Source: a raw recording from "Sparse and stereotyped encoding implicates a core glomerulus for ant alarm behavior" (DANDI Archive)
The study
The authors image the antennal lobe, the brain's first smell centre, in living clonal raider ants (Ooceraea biroi) to ask how alarm pheromones and general odorants are represented across its glomeruli, and how alike this is between individuals.

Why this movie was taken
It is one of many recordings, each with one odour (alarm pheromone, general odorant or paraffin oil control). Here the general odorant 3-hexanone (48%) is given from 2.3 to 7.3 s to a 55-day-old worker (ie1-DsRed, ObirOrco-QF2, 15xQUAS-GCaMP6s). GCaMP6s in olfactory sensory neuron axons brightens as calcium rises. Right antennal lobe, two-photon; up is lateral, right is anterior, though the picture may be rotated or mirrored. Left panel: fluorescence, dim planes brightened up to 5-fold. Right panel: largest dF/F among the planes against the first two volumes, black 0% or less to white +202%; falls are not shown, and movement or depth drift can cause speckle, patches or bright edges. Maximum projection of 8 of 33 planes (35-140 µm deep, 15 µm apart), so depth is lost and signal between planes may be missed. Sideways shifts were corrected per plane. 40 frames, about 1.2 s apart, 0 to 47.18 s; 0.385 µm per pixel.

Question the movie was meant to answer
Does calcium in the antennal lobe change around the 3-hexanone stimulus, and if so where, when and for how long?

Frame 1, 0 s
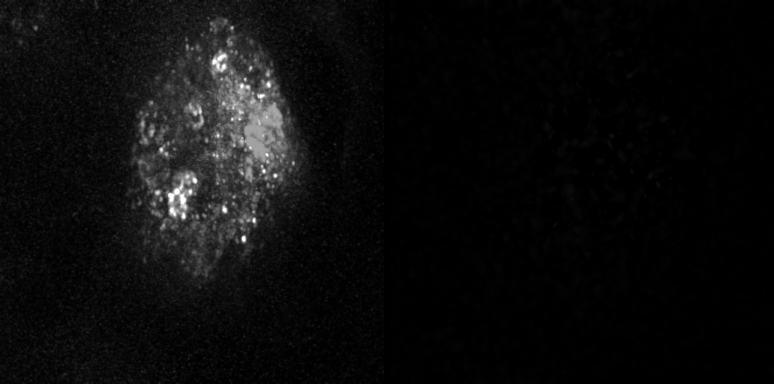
The antennal lobe is at rest, before odour arrives at 2.3 s. Olfactory sensory neurons in the antenna send axons here, and in insects generally, neurons expressing the same receptor converge on one glomerulus, where they synapse onto projection neurons and local interneurons. Clonal raider ants have roughly 500 glomeruli, so an odour can be encoded by which of many small units become active. Because Orco, the shared co-receptor, drives GCaMP6s, the signal reports calcium in the sensory axons, the lobe's input, rather than in the projection neurons that carry its output.

3-Hexanone should open the receptor channels it fits. Spikes would then travel to the axon terminals and admit calcium through voltage-gated channels, raising GCaMP6s fluorescence in the matching glomeruli. The experiment asks which glomeruli respond, and how long they stay active.

The resting axons already outline an oval lobe, with ring-like clusters, bright puncta and a dense patch near one edge. That unevenness probably reflects axon density, reporter level and resting calcium together, so a bright glomerulus is not necessarily an active one. The dF/F map is almost black, with only faint speckle, as expected because this volume contributes to its own baseline; it cannot rule out steady spontaneous firing.

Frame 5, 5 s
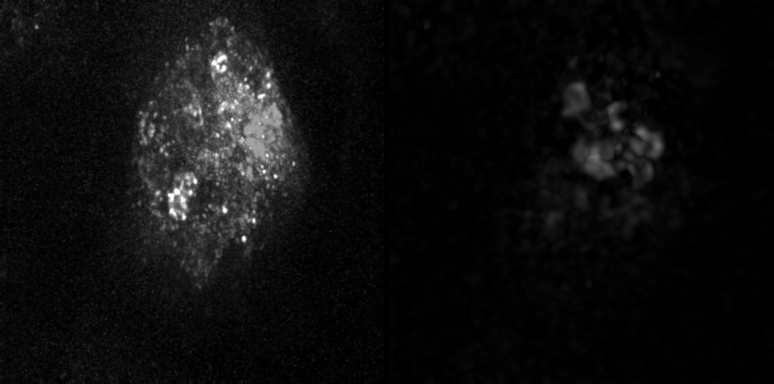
Sensory axons in part of the lobe are now responding to 3-hexanone. At 2 s they were still quiet. By 4 s, with odour on, one curved patch had risen by about 30%, with a faint second patch more centrally. In the projection the curved patch lies over the dense axon region, though the two may sit at different depths. By 5 s a cluster of roughly glomerulus-sized patches is active across the central lobe and over the dense region, with another patch set apart laterally and weak signal medially.

Odour delivery, spiking and GCaMP6s's slow rise probably account for the lag after valve opening. The patchy pattern suits several receptor types detecting this ketone, each feeding its own glomerulus. The early patch may have more sensitive input, but planes in a volume are scanned at different moments.

The brightest ring-like resting clusters stay largely dark in dF/F, supporting the earlier point that resting brightness is not activity. Some puncta change sharpness by 5 s, so depth drift may contribute, though broad, coherent patches favour calcium entry.

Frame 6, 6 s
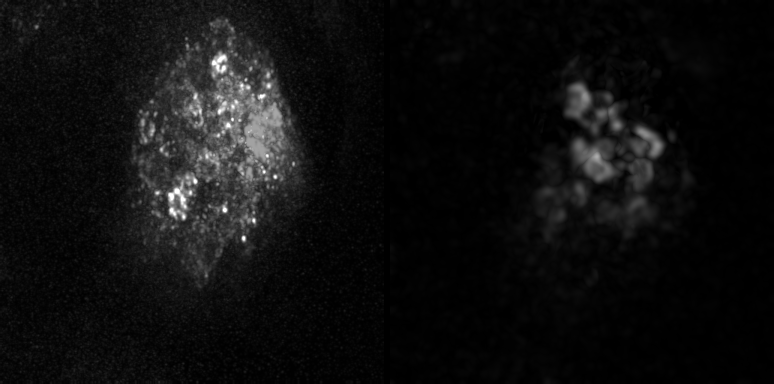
The sensory axons are still accumulating calcium while 3-hexanone continues to flow. The patches active at 5 s keep their positions but grow brighter and more sharply bounded, especially the lateral patch, the central group and the curved one over the dense axon region. Persistence in the same places is what sustained input to particular glomeruli would produce, and it weakens drift as the main explanation. Continued spiking and GCaMP6s's slow rise probably both contribute, so the axons' firing rate may already have levelled off.

More axon territory is also joining: small patches appear just beside the lateral one, and the faint medial signal resolves into several weak patches. These later axons may carry receptors less sensitive to this ketone, recruited by the strong 48% stimulus, or may simply have taken longer to cross detection.

Several patches are brighter at their rims. In honeybees, sensory terminals concentrate in the glomerular cortex, so this may be anatomical, although slight movement can also brighten edges.

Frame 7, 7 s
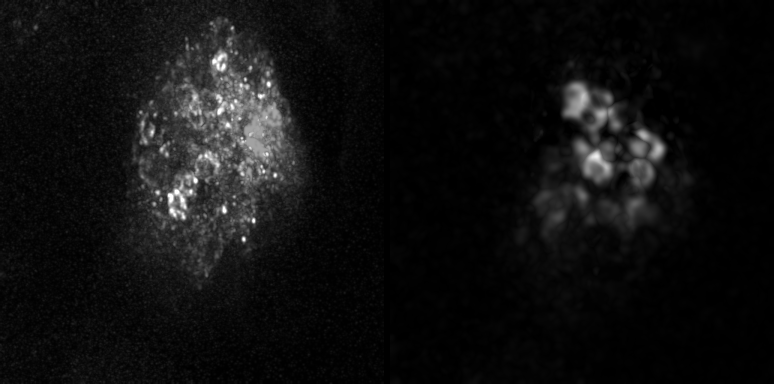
The sensory axons are still gaining calcium as odour delivery ends, mostly in glomeruli that were already active. The lateral patch rises by about half, to roughly 120% above baseline, and its ring-shaped neighbours nearly double. The curved patch, the one nestled inside its bend and the round one beside it also brighten. Medial signals strengthen slightly but remain weak and diffuse. Little new territory joins, so the set of responding receptor types seems largely established. Some small central patches barely rise, so receptor types probably differ in how quickly their input levels off or adapts.

The most active central glomerulus now also stands out as a ring in the fluorescence itself, matching its bright rim in dF/F. That favours terminals concentrated around the glomerular edge over a movement artefact there. The dense axon region keeps its extent and brightness, as do most resting clusters, so displacement explains little of the gain. Continued spiking and slow GCaMP6s kinetics still cannot be separated.

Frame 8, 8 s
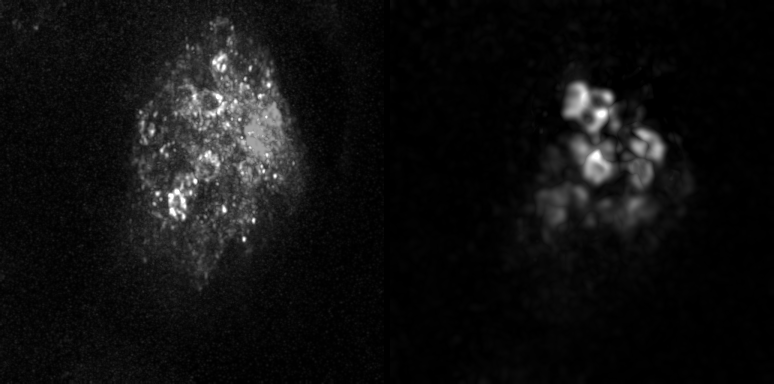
The sensory axons hold their calcium about a second after the valve closed, and responding glomeruli now differ in how fast they gain. The lateral patch's ring-shaped neighbours rise the most, by more than half, especially where they meet, and one also becomes clearer as a ring in the fluorescence itself, which favours real calcium entry around its edge. The lateral patch, the central glomerulus and the curved patch's nestled partner rise more modestly. In contrast, the curved patch and the round one beside it nearly level off. Both weak medial areas gain a little.

Continued gain after valve closure probably reflects odour lingering in the air line and antennal sensilla, plus slow GCaMP6s kinetics. Differences between glomeruli suggest that receptor types adapt or release the ketone at different rates, though one interval cannot establish this.

The resting clusters and the dense axon region keep their extent and brightness, so these differences are unlikely to come from movement.

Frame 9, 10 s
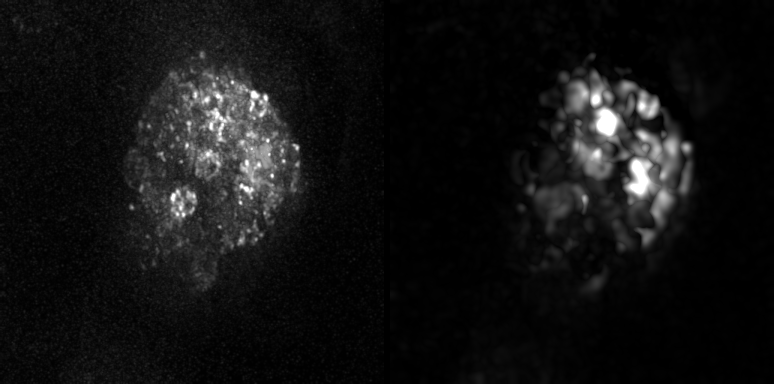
The brain has probably shifted in depth or tilted, bringing different tissue into the imaged planes. The lobe's pointed lateral end disappears, its outline becomes rounder, and the resting axon clusters and puncta are rearranged within about a second. Calcium alone would brighten or dim axons in place, not redraw their anatomy. Contraction of head or gut muscles could move the brain this way, but whether the odour provoked it is unknown.

The new, very bright patches between the lateral and central glomeruli and near the dense axon region, and the strips along the lobe's edge, therefore cannot be counted as newly recruited receptor types. Bright axons moving into formerly dim places would raise dF/F similarly.

Some calcium response probably persists: the central glomerulus keeps its position and ring shape, though dimmer, and the lateral and one weak medial patch remain recognisable. Their dimming could be early decay or displacement, so this volume cannot time the response's end.

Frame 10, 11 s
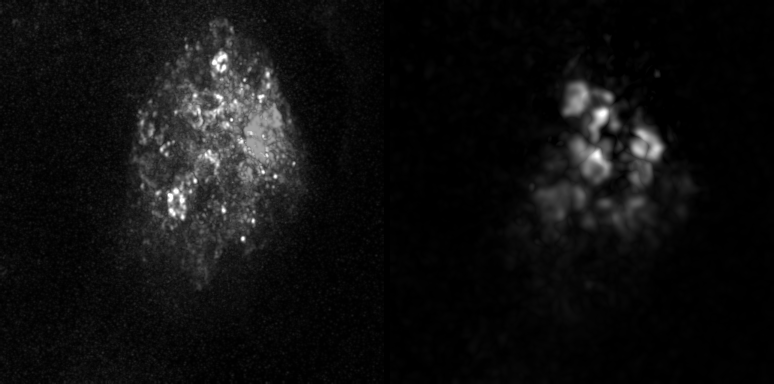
The sensory axons are still holding raised calcium about four seconds after the valve closed, now that the brain has moved back to nearly its earlier position. The lobe regains its pointed lateral end and dense axon region, and the edge strips and very bright patches of 10 s disappear together. Such a fast, reversible change across the tissue confirms that most of that extra signal was displacement, and suggests a brief movement, perhaps muscular, rather than lasting drift.

The familiar glomeruli re-emerge in the same map, so the same receptor types still carry the response, but they have begun to part ways. The lateral patch and central glomerulus return some 15–20% weaker than at 8 s and do not recover with the anatomy, so their inputs have probably passed their peak. The curved patch and the one nestled in its bend are slightly stronger than before the movement, so their axons may still be gaining calcium. Weak medial patches persist. Lingering odour, continued firing and slow calcium clearance or GCaMP6s decay could all sustain the response; one volume cannot separate them.

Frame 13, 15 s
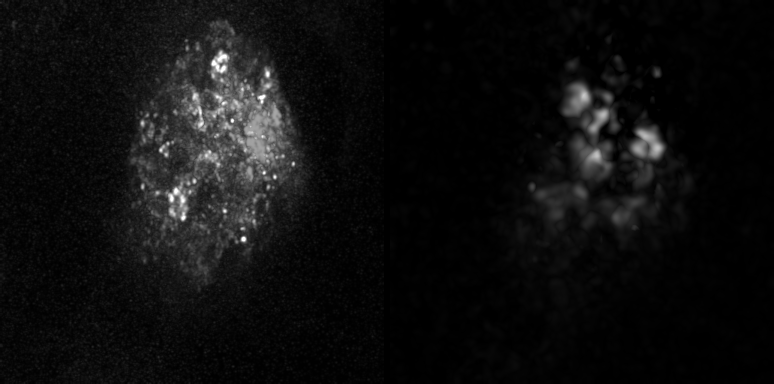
The sensory axons are beginning to clear their calcium, slowly and unevenly, about five to seven seconds after the valve closed. Most glomeruli hold until about 12 s and then ease. The curved patch and its nestled partner crest latest, at about 12–13 s. By 15 s the central glomerulus and the lateral patch's ring-shaped neighbours have lost about a third of their signal since 11 s, while the lateral patch and the curved patch lose little. The round glomerulus beside the curved patch and the weak medial areas fade further towards background.

The same map persists as it dims, as expected if firing wanes and terminals pump calcium out. GCaMP6s decays over a second or two in many neurons, so the strongest glomeruli probably still receive some input, perhaps from lingering ketone or slowly adapting receptors.

The central ring also fades in the fluorescence itself, supporting falling calcium. Unresponsive axons have dimmed too, probably by bleaching, but only by about 4% since 11 s, too little to explain the central loss. Nearby resting clusters change shape, so slight depth drift may contribute, and the new lateral specks are not convincing recruitment.

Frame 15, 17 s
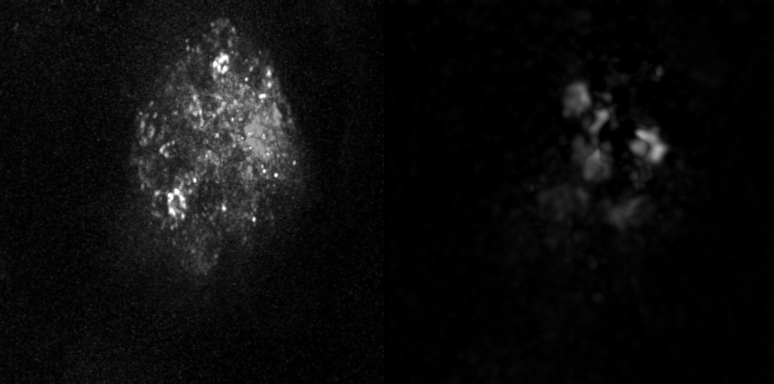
Calcium clearance continues and separates the sensory axons by glomerulus, nearly ten seconds after the valve closed. The lateral patch, which had held at 15 s, loses about a third of its signal by 17 s, joining a similar loss in its neighbours and in the central glomerulus, whose ring is now hard to pick out in the fluorescence itself. The curved patch loses only a few percent and now dominates the map, while its nestled partner drops by about a quarter. The round glomerulus beside them has faded to a faint remnant, and the posterior medial area sinks to haze faster than the anterior one.

The curved patch was also the first to respond. Early onset and late decay together would fit a receptor sensitive enough to keep detecting traces of ketone as it washes out, though slow adaptation or slow calcium removal could also prolong its signal.

The main resting clusters largely keep their places, so falling calcium explains the broad dimming better than displacement. The lateral specks fade too, supporting the doubt about recruitment there.

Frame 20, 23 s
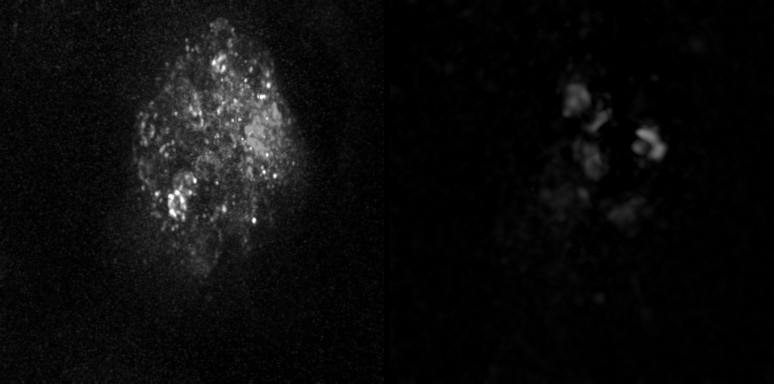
The sensory axons still hold some calcium about 16 seconds after the valve closed, but clearance has slowed to a gentle, uneven decline. The central glomerulus and the strip where the lateral patch's neighbours meet lose about a third of their signal, and the medial areas sink further into haze. The lateral patch dips at 18 s, recovers by 19 s and ends about a quarter lower, so its sharp fall has not continued. The curved patch dims but remains strongest, again fitting a slowly ending input.

Unresponsive axons are now about 20% dimmer than at the start, probably through bleaching, so dF/F understates how much calcium remains. A tail this long outlasts the decay of GCaMP6s alone. Some receptor neurons probably keep firing, either because ketone lingers around the sensilla or because their channels close slowly; slow calcium removal from terminals is another possibility.

At 18 s a strip along the lateral-anterior margin brightens with scattered speckle and is gone a second later. That is probably another brief brain movement, smaller than the one at 10 s, rather than new receptor input. The curved patch's nestled partner only flickers, so its decay cannot be timed.

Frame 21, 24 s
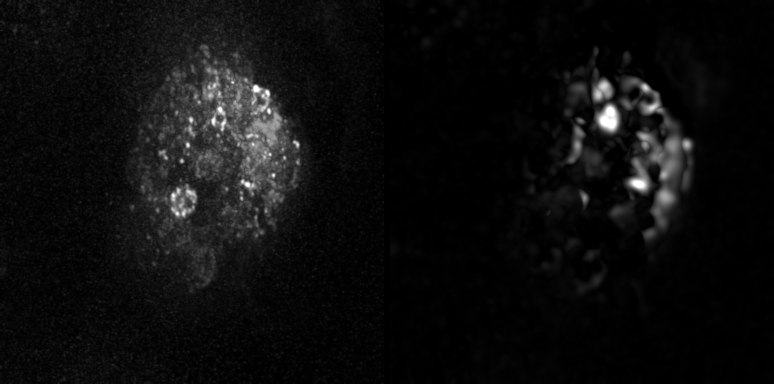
The brain has probably shifted again, strongly this time, so most of the sudden signal is displaced axons rather than a second odour response about 17 seconds after the valve closed. The lobe loses its pointed lateral end and becomes rounder, and a resting axon cluster on the posterior side now appears as a more complete ring, as if cut at another depth. A broad strip lights up along the anterior margin, with very bright patches between the lateral and central glomeruli and near the dense axon region.

This closely resembles the 10 s shift, suggesting the tissue moves along a similar path each time. Recurrence long after odour delivery makes spontaneous head or gut muscle contraction more likely than a movement locked to 3-hexanone, though this is a guess.

Faint signal remains where the lateral, central and one medial patch were, but the curved patch can no longer be securely identified. Calcium decay cannot be judged from this volume.

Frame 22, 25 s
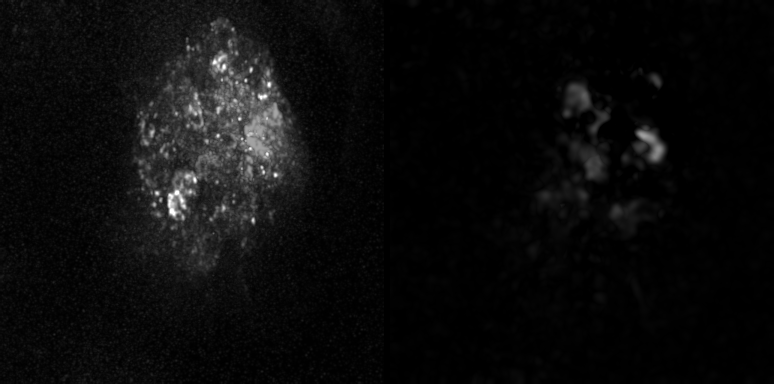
The sensory axons still carry a calcium response about 18 seconds after the valve closed, visible again now that the brain has moved back, and it is no longer weak everywhere alike: the curved patch keeps about 70% of its peak while the lateral and central patches keep roughly a third. Within one volume the lobe regains its pointed lateral end and dense axon region. The anterior strip and the very bright patches of 24 s vanish together, far too abruptly and widely for calcium clearance. That supports displacement over a second odour response, and two full recoveries suggest the tissue springs back to a stable resting position.

The same receptor map re-emerges: the curved patch, still strongest, with its fainter nestled partner, then the lateral and central patches and weak medial haze. The curved glomerulus was therefore only hidden at 24 s, and its input probably still outlasts the others, through lingering ketone, slow adaptation or slow calcium removal. A small spot at the anterolateral margin is probably residual misalignment, because it lies outside the established map.

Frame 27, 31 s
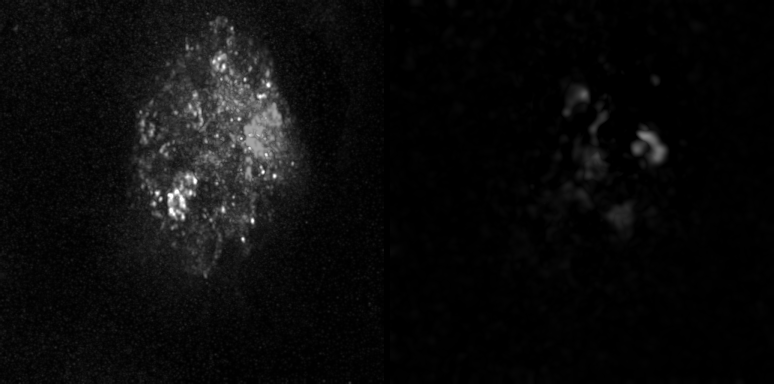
The sensory axons are still clearing calcium slowly, and the response persists about 24 seconds after the valve closed. The resting clusters hold their places throughout, so this stretch reads decay better than the volumes around the 24 s shift. The lateral patch thins to a faint rim with one brighter spot, the central glomerulus sinks from a weak ring towards haze, each losing about a third since 25 s, and the posterior medial area fades to a trace. The anterior medial patch only fluctuates. Unresponsive axons are now more than 20% below their starting brightness, probably through bleaching, so a patch near background has not necessarily cleared its calcium.

The curved patch loses about a fifth and stays strongest. Its nestled partner regains brightness by 27 s and then holds, so its faintness at 25 s was probably incomplete realignment. These neighbours may be two receptor types, or parts of one folded glomerulus, sharing a long-lasting input. Ketone trapped near the sensilla, slow adaptation or slow calcium removal would all fit. A thin strip where the lateral patch's neighbours met also persists.

The anterolateral spot shrinks gradually, consistent with tissue still settling after the shift.

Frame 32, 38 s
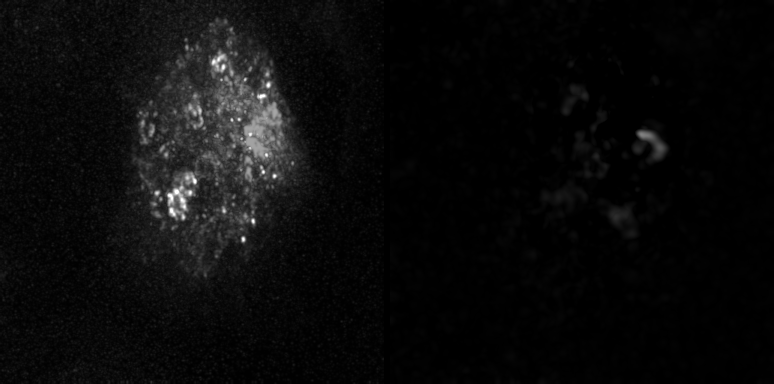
The lobe's response to 3-hexanone is narrowing towards the curved patch about 30 seconds after the valve closed, with the anterior medial patch as a weak companion. The resting axon clusters keep their places, and unresponsive axons barely dim over this stretch, so falling calcium explains the loss better than another brain shift or bleaching. The lateral patch loses its remaining bright spot and fades to haze. The strip where its neighbours met is nearly gone by 38 s, and the central glomerulus is only faint fragments. The anterior medial patch fluctuates and loses about a third, against a half or more in the lateral and central patches.

The curved patch remains clearly strongest. Its posterior arm hardly fades while its anterior arm loses about a third, and its nestled partner fades more than either. This weakens my suggestion that they share one long-lasting input, and favours separate receptor types, although a slight tilt could dim one part of a folded glomerulus.

If ketone around the sensilla were the only cause of the tail, receptor sensitivity would have to set these differences. Slow receptor shut-off or calcium removal specific to certain axons would fit equally well.

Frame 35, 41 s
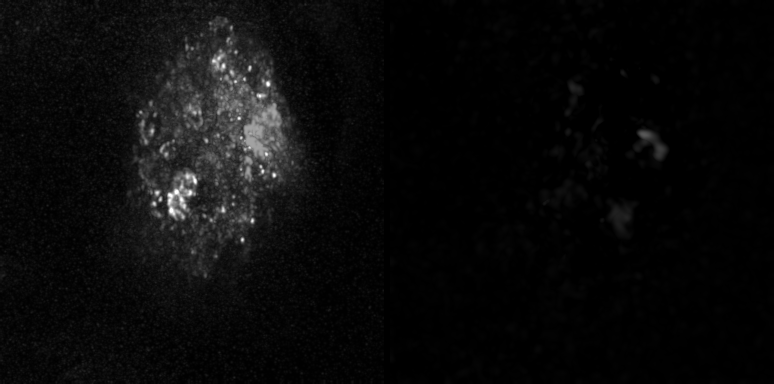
The sensory axons are still slowly clearing calcium about 34 seconds after the valve closed, and even the longest-lasting input is weakening. The curved patch dims by about a quarter to a third and loses its smooth outline but stays strongest, while its nestled partner sinks towards background. That again suggests separate receptor types, although slight tilt could contribute. The lateral patch thins to a faint strip, and the central glomerulus breaks into specks barely above noise.

The anterior medial patch barely declines and is now the second clearest signal. Like the curved patch it keeps over a third of its peak, whereas the lateral and central glomeruli keep less than a tenth. Its input was weak from the start, so persistence does not simply follow response strength. It may have a slowly adapting receptor or slow calcium removal, but slow drift in depth could also hold up such a diffuse signal. Bleaching alone would work against it, pushing the weakest signals under first.

The main resting clusters keep their places with only small changes in sharpness, so falling calcium remains the likeliest cause of the broad dimming.

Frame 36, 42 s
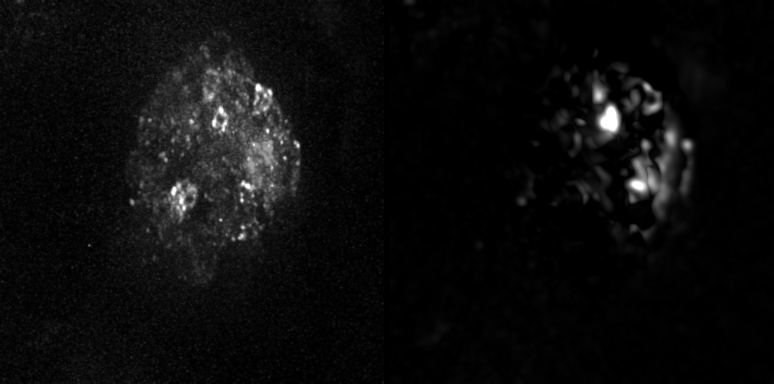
The brain has probably shifted a third time, so this burst of signal is not a new odour response about 35 seconds after the valve closed. Within one volume the lobe loses its bright, pointed lateral end and becomes rounder, and its resting axon clusters rearrange. The strongest dF/F patch, between the former lateral and central glomeruli, coincides with a small resting ring that was not there at 41 s. A second ring near the anterolateral margin also matches a ring in dF/F. Axons moving into formerly dim places explain both better than calcium entry does.

The anterior strips and the patch near the dense axon region repeat the 10 s and 24 s pattern, so the tissue again seems to follow a similar path. Recurrence at unequal intervals without further odour favours spontaneous muscle contraction, though the muscle is a guess.

The curved and anterior medial patches can no longer be identified, so their remaining calcium cannot be judged until the lobe moves back.

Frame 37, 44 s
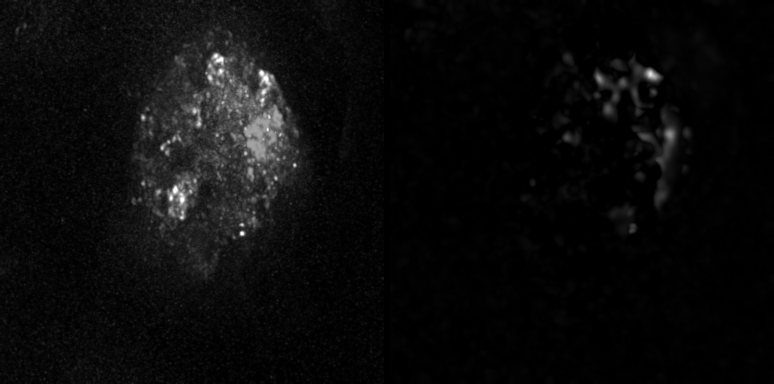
The brain is moving back towards its resting position but has probably not fully arrived, so most of the remaining signal is still displaced axons. The dense axon region returns, and the small resting ring between the former lateral and central glomeruli disappears together with its very bright dF/F patch. The second bright patch, near the dense region, also vanishes. Such abrupt losses within one volume support displacement over calcium clearance.

The strip along the anterior margin persists, though dimmer, and a branching network with one bright spot crosses the lateral end. At 11 s and 25 s the lobe had regained its map more completely by the next volume, so this return is probably slower or was sampled midway.

A faint medial patch may be the persistent anterior medial input, but the brighter speck beside it lies close to sharp resting puncta and could be misalignment. The curved patch still cannot be securely identified. Its absence does not show that its calcium has cleared, and the response's end remains untimed.

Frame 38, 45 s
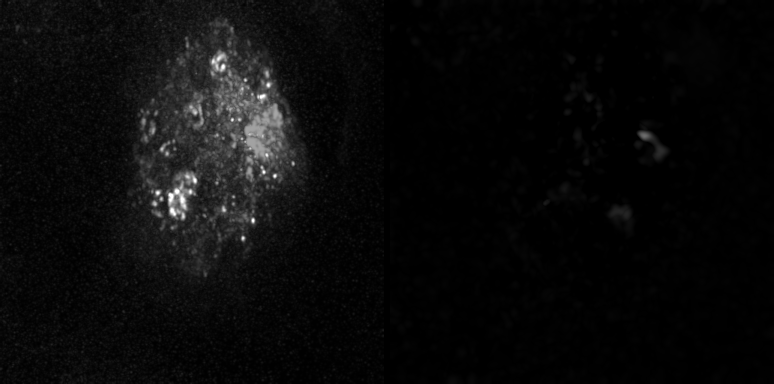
The brain has settled back near its resting position, revealing that part of the 3-hexanone response still persists about 38 seconds after the valve closed. The lobe regains its pointed lateral end and ring-shaped resting clusters, while the anterior strip and branching lateral network vanish together within one volume, confirming them as displaced axons. The return spanned two volumes, against one after the earlier shifts.

The curved patch reappears in its old place and is again strongest, so its axons had not cleared their calcium at 44 s; they were only hidden. Its posterior end is about twice as bright as its anterior end, continuing a difference already present at 38 s, so axons at that end probably hold calcium longest, although slight misalignment may exaggerate it. The anterior medial patch also returns, without the speck beside it, which was therefore probably misalignment. Its survival through another shift makes slow depth drift a less likely explanation for its persistence.

The lateral and central glomeruli are now down to specks near noise, and the nestled partner is barely detectable, though bleaching could hide a small remaining rise in them. Two inputs thus clearly outlast the rest, through slow receptor shut-off, lingering ketone or slow calcium removal.

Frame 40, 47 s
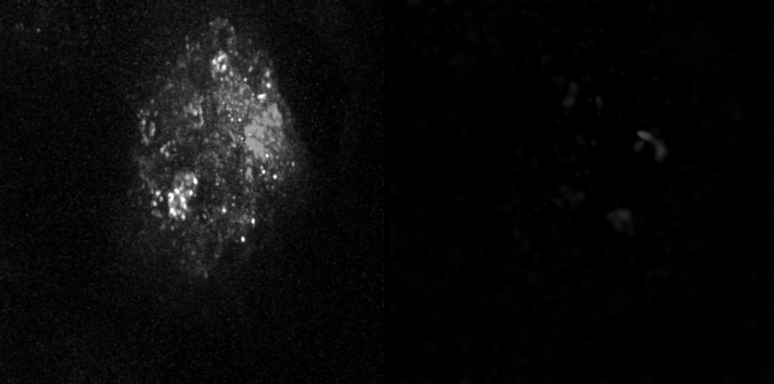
The sensory axons have still not fully cleared their calcium when the recording ends, about 40 seconds after the valve closed. The resting clusters hold their places as the lobe settles. The curved patch dims further but stays strongest, near 50% above baseline at its posterior end, and the anterior medial patch barely changes. The curved patch's nestled partner becomes clearer and the scattered lateral specks resolve into a faint strip, probably through better realignment rather than renewed firing. Unresponsive axons end about a quarter dimmer than they began, probably through bleaching, so these values understate the calcium that remains.

Overall, 3-hexanone was followed by calcium entry in a limited set of glomeruli from about 4 s, strongest around 8–12 s, then by decay at different rates. The 10, 24 and 42 s bursts were probably brain movement. The tail's full length is unknown, and lingering ketone, slow receptor shut-off and slow calcium removal remain unseparated. In another recording of this ant, ethanol did not evoke the lateral, central and curved map, so airflow or solvent alone is an unlikely cause, though this recording contains no paraffin oil control.

